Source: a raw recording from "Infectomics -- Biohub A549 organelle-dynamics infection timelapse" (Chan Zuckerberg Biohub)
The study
Live A549 human lung adenocarcinoma cells carrying fluorescent reporters are filmed by light-sheet fluorescence and label-free imaging, with or without Zika virus (MOI 5), to follow organelles over time. With this marker there are 6 uninfected fields and 30 Zika fields.

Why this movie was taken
It is one field of the uninfected control (no virus or vehicle added), taken as part of a systematic collection and not chosen for any event. Left panel: fluorescence, green = TOMM20 (mitochondria), magenta = pAL17 (viral infection reporter). From general knowledge, not the record, such sensors are anchored in the endoplasmic reticulum and move into the nucleus when cut by the viral protease. Right panel: label-free phase of the same field, one plane. 61 frames, 30 min apart, from 5 h to 35 h after the other wells were infected; 0.227 µm per pixel. Fluorescence is a projection that may not span the whole cell depth, shown at gamma 0.7 with fixed contrast; the brightest parts can saturate. Bleaching, drift and focus are uncorrected. Fields of one well may overlap, so they are not independent replicates.

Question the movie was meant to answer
Without virus, how do the mitochondria, the reporter's brightness and location, and the cells' shape and number behave over 30 h, as a baseline for the infected wells?

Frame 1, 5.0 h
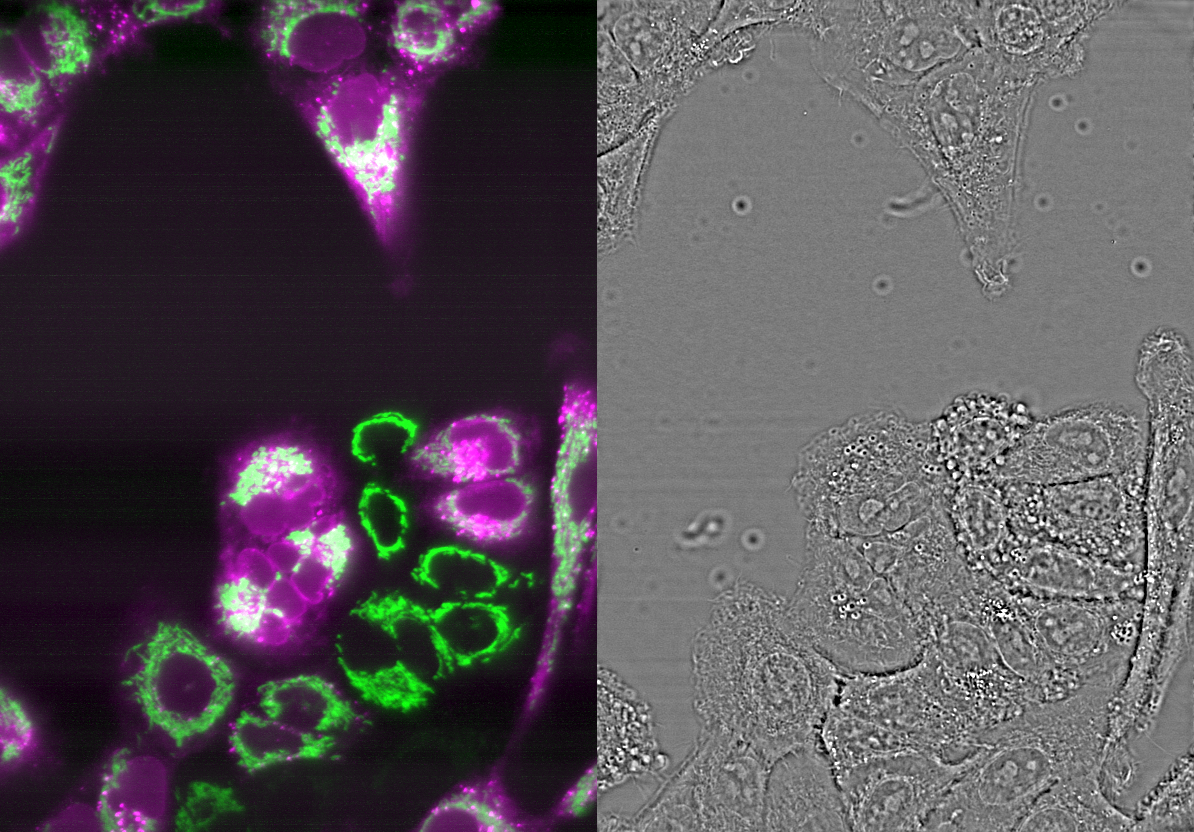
These are A549 cells, an epithelial line from human lung adenocarcinoma that grows in adherent islands, crawls into open space and keeps dividing. TOMM20, a receptor of the outer-membrane import complex, marks their mitochondria, which normally fuse, divide and travel along microtubules. pAL17 should report infection: sensors of this type are generally held at the ER until viral protease frees them to enter the nucleus. With no virus here, the movie tests how much mitochondria, reporter and cell shape vary on their own.

The culture is subconfluent, with two islands facing a cell-free gap. A tapered cell from one island extends a protrusion into it, and an elongated cell borders the other. Flat, attached cells with clear nuclei and nucleoli suggest a mostly healthy population, though some carry many refractile granules, probably vesicles or lipid droplets.

Reporter expression is very uneven: some cells are bright, while neighbours show only TOMM20. In expressing cells, pAL17 lies in the cytoplasm and in bright puncta, but also fills many nuclear areas. Nuclear-area signal therefore cannot by itself mean infection, although the projection may add ER above or below the nucleus. Mitochondria form perinuclear rings and short networks in many cells, and dense masses beside the nuclei in several bright reporter cells, where saturation hides their structure.

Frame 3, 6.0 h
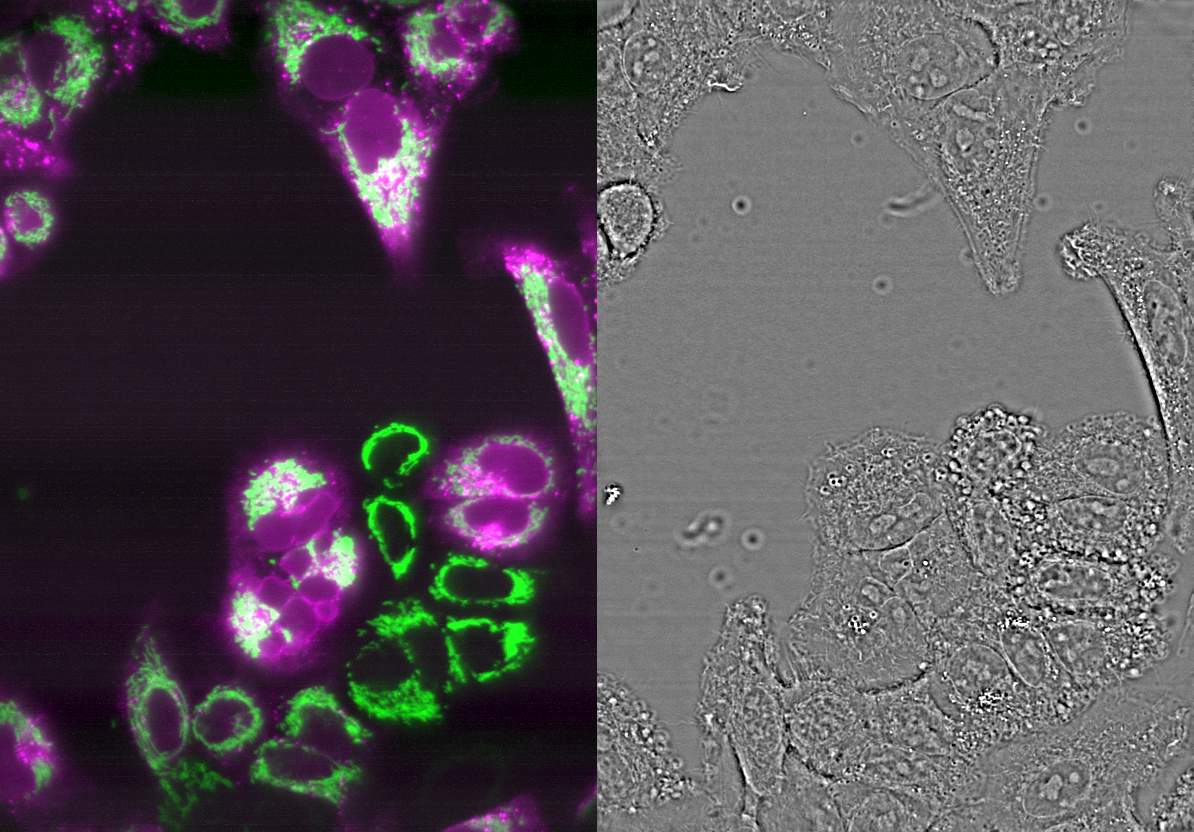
The control cells are actively cycling. At the lower edge of the lower island, a flat cell with a mitochondrial ring around its nucleus entered mitosis and divided within half an hour. By 5.5 h two round daughters sat side by side, each with a bar of condensed chromatin, still tethered by retraction fibres, the thin strands that in other cells guide respreading. By 6.0 h both had flattened, one stretched and one compact. Each inherited TOMM20-labelled mitochondria, which again surround its nucleus. A second cell was round at the edge of the upper island at 5.5 h; by 6.0 h it is a compact teardrop pressed against a neighbour across a sharp border. That fits a fresh division, but the neighbour lies mostly out of view.

The elongated cell is crawling into the gap: its front has advanced and its long tail has been drawn in, probably by actomyosin contraction.

In the bright reporter cluster, pAL17 outlines several adjoining nuclear lobes, consistent with reporter in the ER-continuous nuclear envelope. A thin cell border separates the lobes into two groups, each with its own dense mitochondrial mass, so these are two neighbouring cells with lobed or multiple nuclei. The masses persist, so such clustering occurs without virus.

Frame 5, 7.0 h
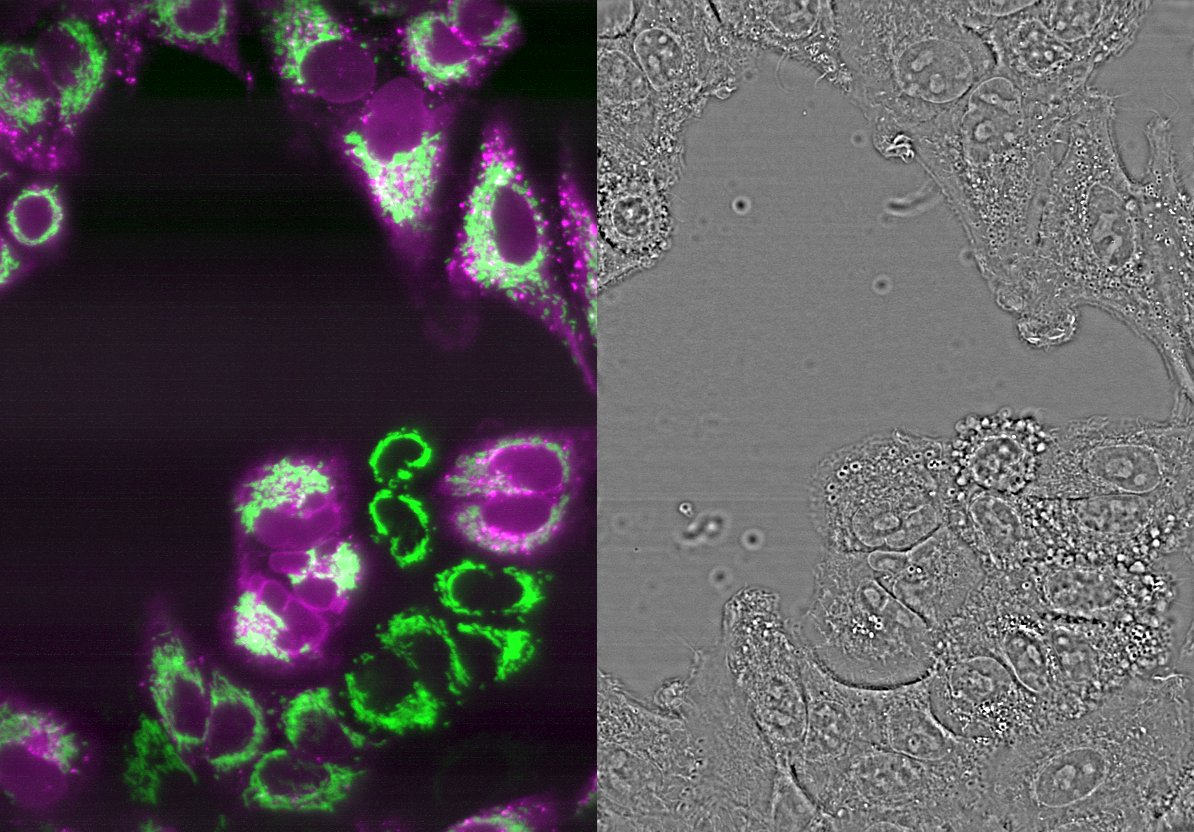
The elongated cell has finished crossing its side of the gap and is settling beside the tapered cell of the upper island. At 6.5 h it was narrow, with ruffles ahead of it. By 7.0 h it has broadened, still trailing a thin tail, and its mitochondria have spread from a file along one side of the nucleus into a surrounding collar. That probably reflects microtubules and cytoplasm rearranging as the cell changes shape.

Its protrusion has also swung round. The ruffles that led it at 6.5 h are gone, and a new ruffling tip, probably driven by actin assembly, now pushes into the gap between this cell and the point of the tapered cell. Faint pAL17 reaches this tip, but mitochondria stay behind. A thin lamella also spreads from the cell across the gap's lower corner toward the lower island.

The compact cell from the earlier division has elongated against its apparent sister. The rounded upper-island cell has respread with one visible nucleus; because it lies at the field edge, division remains unproven.

pAL17 shows no clear new nuclear accumulation, so migration and respreading here leave its baseline pattern largely unchanged.

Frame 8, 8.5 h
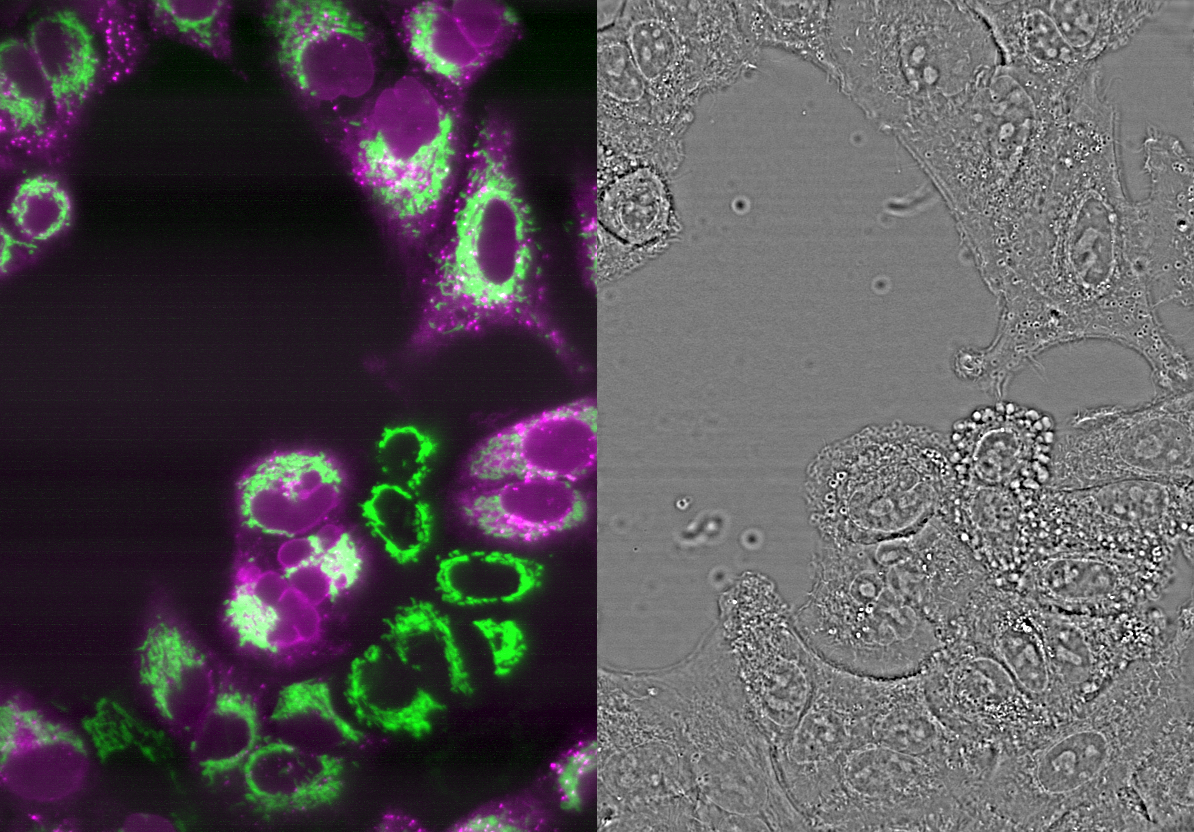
The collar-bearing cell is probing the gap and pulling tight between two arms. Its ruffling arm came closest to the lower island at 7.5 h. By 8.5 h the arm had narrowed to a small bulb and a thin strand ending just short of the granule-rich cell, without clear contact. The smoothly concave edge between arm and tail suggests actomyosin tension between anchored points. A few mitochondria and pAL17 puncta have entered the arm's base, but no mitochondria are seen at the tip.

In the uppermost bright reporter cell, mitochondria have spread from a one-sided cap into an arc around the nucleus, so such clustering is reversible; its two neighbours keep dense masses. The granule-rich cell now has larger refractile bodies around its rim (droplets, vacuoles or blebs) and a patchier TOMM20 ring, possibly stress. The lamella at the gap's lower corner now meets the lower island along a smooth edge.

pAL17 still shows no clear new nuclear accumulation.

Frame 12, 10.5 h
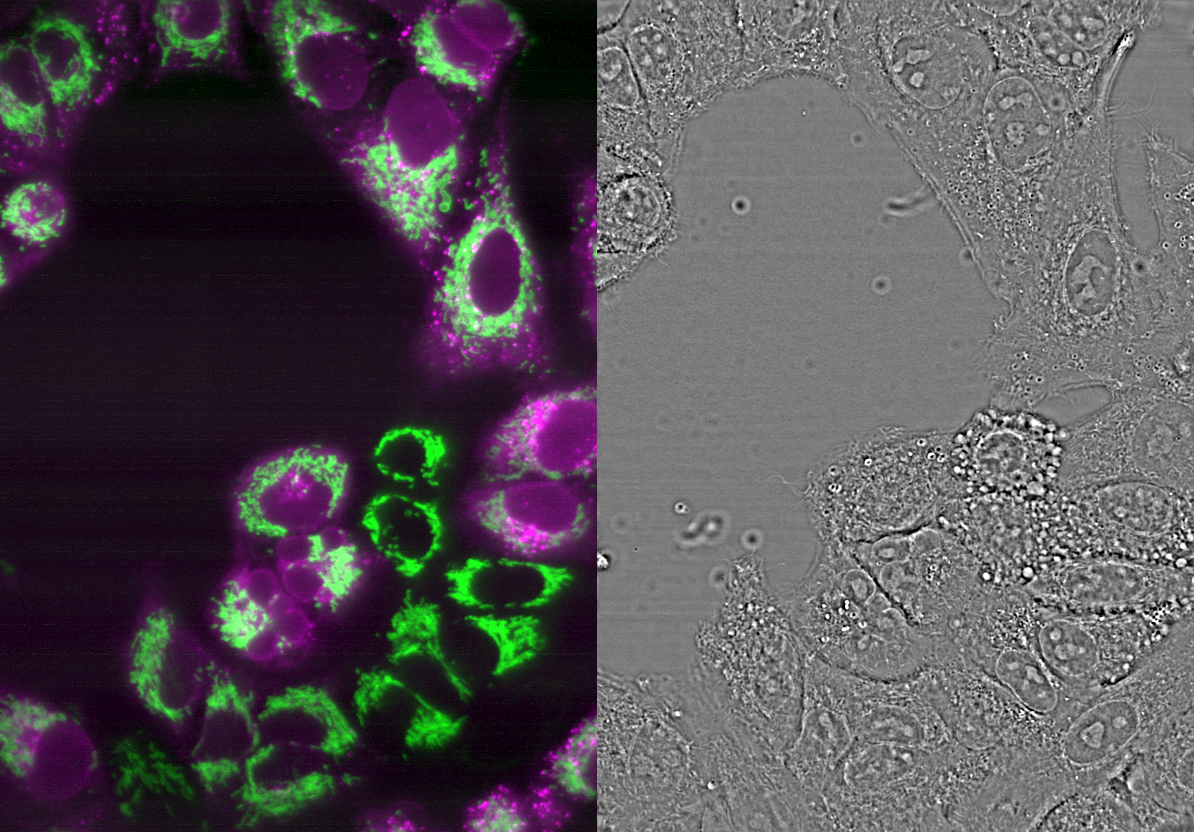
The two islands are joining where the collar-bearing cell has spread across the narrowest part of the gap. Its two arms have given way to one broad lamella: the bay between them filled progressively from 9.0 h, leaving only a small slit above the lower island at 10.5 h. Actin-driven spreading has probably overcome the tension that held the edge concave. pAL17 puncta and a few short mitochondria follow behind the thin front, but most mitochondria still ring the nucleus.

The two lobed cells of the bright reporter cluster keep their dense mitochondrial masses on opposite sides of the border between them, while in the uppermost reporter cell the mitochondria continue to spread around the nucleus. Among the TOMM20-only cells below, two adjoining cells whose mitochondria had looked like one broad arc have drawn apart; one now trails strands along its elongated nucleus, probably as these crowded cells reshape.

The upper granule-rich cell keeps its refractile rim, while its lower neighbour's has become less prominent; neither has detached. pAL17 again shows no clear nuclear shift.

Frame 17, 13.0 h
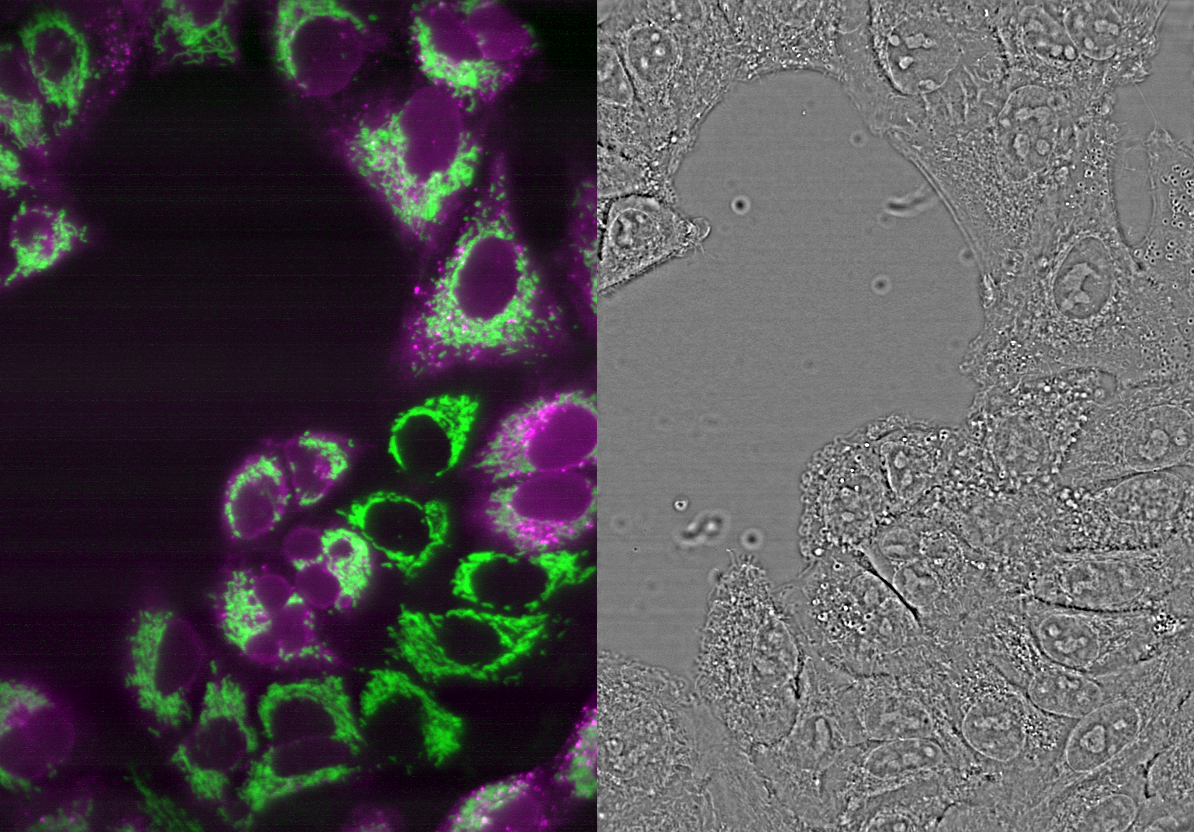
The lower island has gained a cell: the uppermost bright reporter cell, at its gap-facing edge, divided within about 90 minutes. Flat at 10.5 h, it was round at 11.0 h, tethered by retraction fibres, with its mitochondria broken into short pieces around a cleared centre. In other cells, Cdk1-activated Drp1 fragments mitochondria at mitosis and helps share them between daughters [PMC7998912]. At 11.5 h two parallel chromatin bars mark anaphase, and by 12.0 h two daughters had formed and were respreading, each with a mitochondrial ring. pAL17 passed to both without strong nuclear accumulation, so mitotic nuclear-envelope breakdown did not leave an infection-like pattern.

The upper granule-rich cell has flattened, largely lost its refractile rim and spread upward, and the slit beside it has closed, so the two islands are now sealed together there. Any stress in this cell was therefore reversible.

In the bright lobed cells, the dense mitochondrial masses have loosened, with strands now encircling a small nuclear lobe, so this clustering also varies without virus. The cell at the opposite gap edge has begun extending a pointed protrusion, with mitochondria shifting toward its base.

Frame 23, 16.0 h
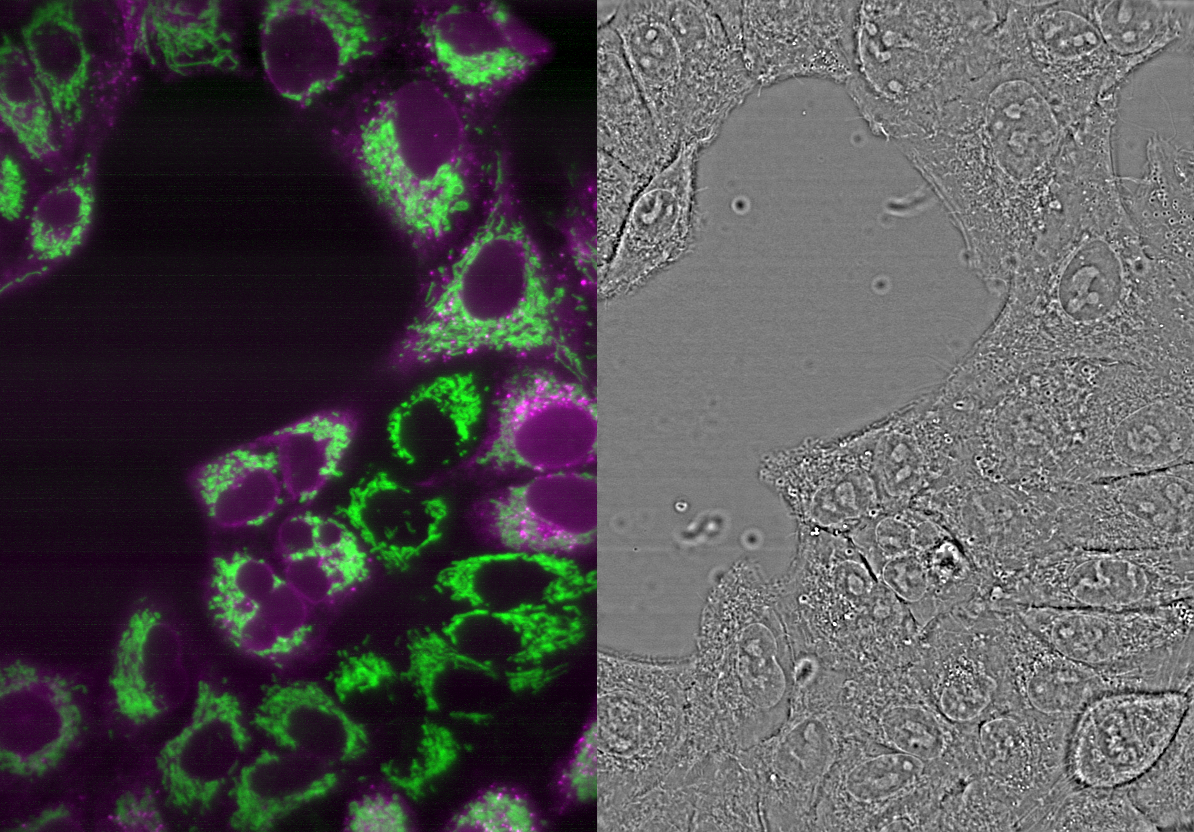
The lower island has added another cell. A cell expressing TOMM20 but little pAL17 was flat at 14.0 h, with its mitochondria in an arc. By 14.5 h it had rounded up and the arc had broken into short pieces; by 15.0 h two TOMM20 clusters marked its daughters, which have since flattened among their neighbours. This repeats the mitotic fragmentation seen in the earlier reporter-positive division, so it does not depend on pAL17 expression. Nearby, another cell has now rounded and trails retraction fibres, probably entering mitosis. It shows almost no TOMM20 signal, so counting by fluorescence would miss some cells.

The joined islands now share one smoothly curved front. The earlier pAL17-positive daughters have spread, and one pushes a pointed lamella into the gap. The cell across the gap has lost its pointed protrusion and realigned along its own edge.

In the bright lobed cells, mitochondria now thread between nuclear lobes, continuing their dispersal. pAL17 still shows no clear nuclear shift.

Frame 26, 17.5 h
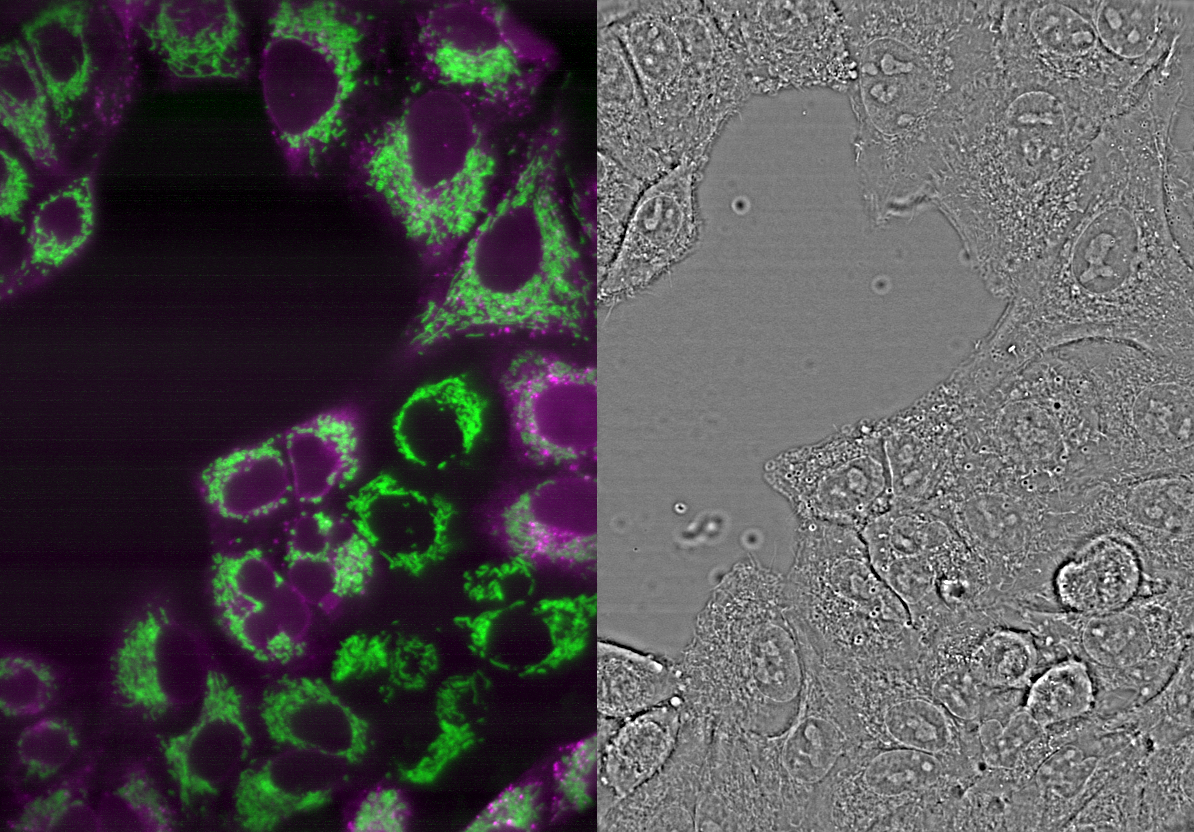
The control cells are now in a burst of division. At the gap's lower corner, a pAL17-expressing cell was still flat at 16.5 h and spherical at 17.0 h, its short mitochondria displaced toward the rim. By 17.5 h two daughters lay side by side, each with a TOMM20 ring. pAL17 reached both without marked nuclear accumulation, again arguing against mitosis mimicking infection.

The TOMM20-poor cell that was round at 16.0 h had given two flattening daughters by 16.5 h, confirming mitosis. In the lower island, a TOMM20-only cell was rounding at 17.0 h with its long mitochondrial arcs broken into pieces; it remains round, so division is unproven. Below it, a neighbour lost its nuclear outline by 17.0 h while still nearly flat, and two compact daughters with fragmented mitochondria lay in its place at 17.5 h, so some cells round only briefly.

At the top of the gap, a cell extended a broad lamella by 16.5 h, probably by actin assembly, and has held it since. Its mitochondria lag behind, around and beside the nucleus. Other cells of the upper island have also spread across most of a second opening at the field edge.

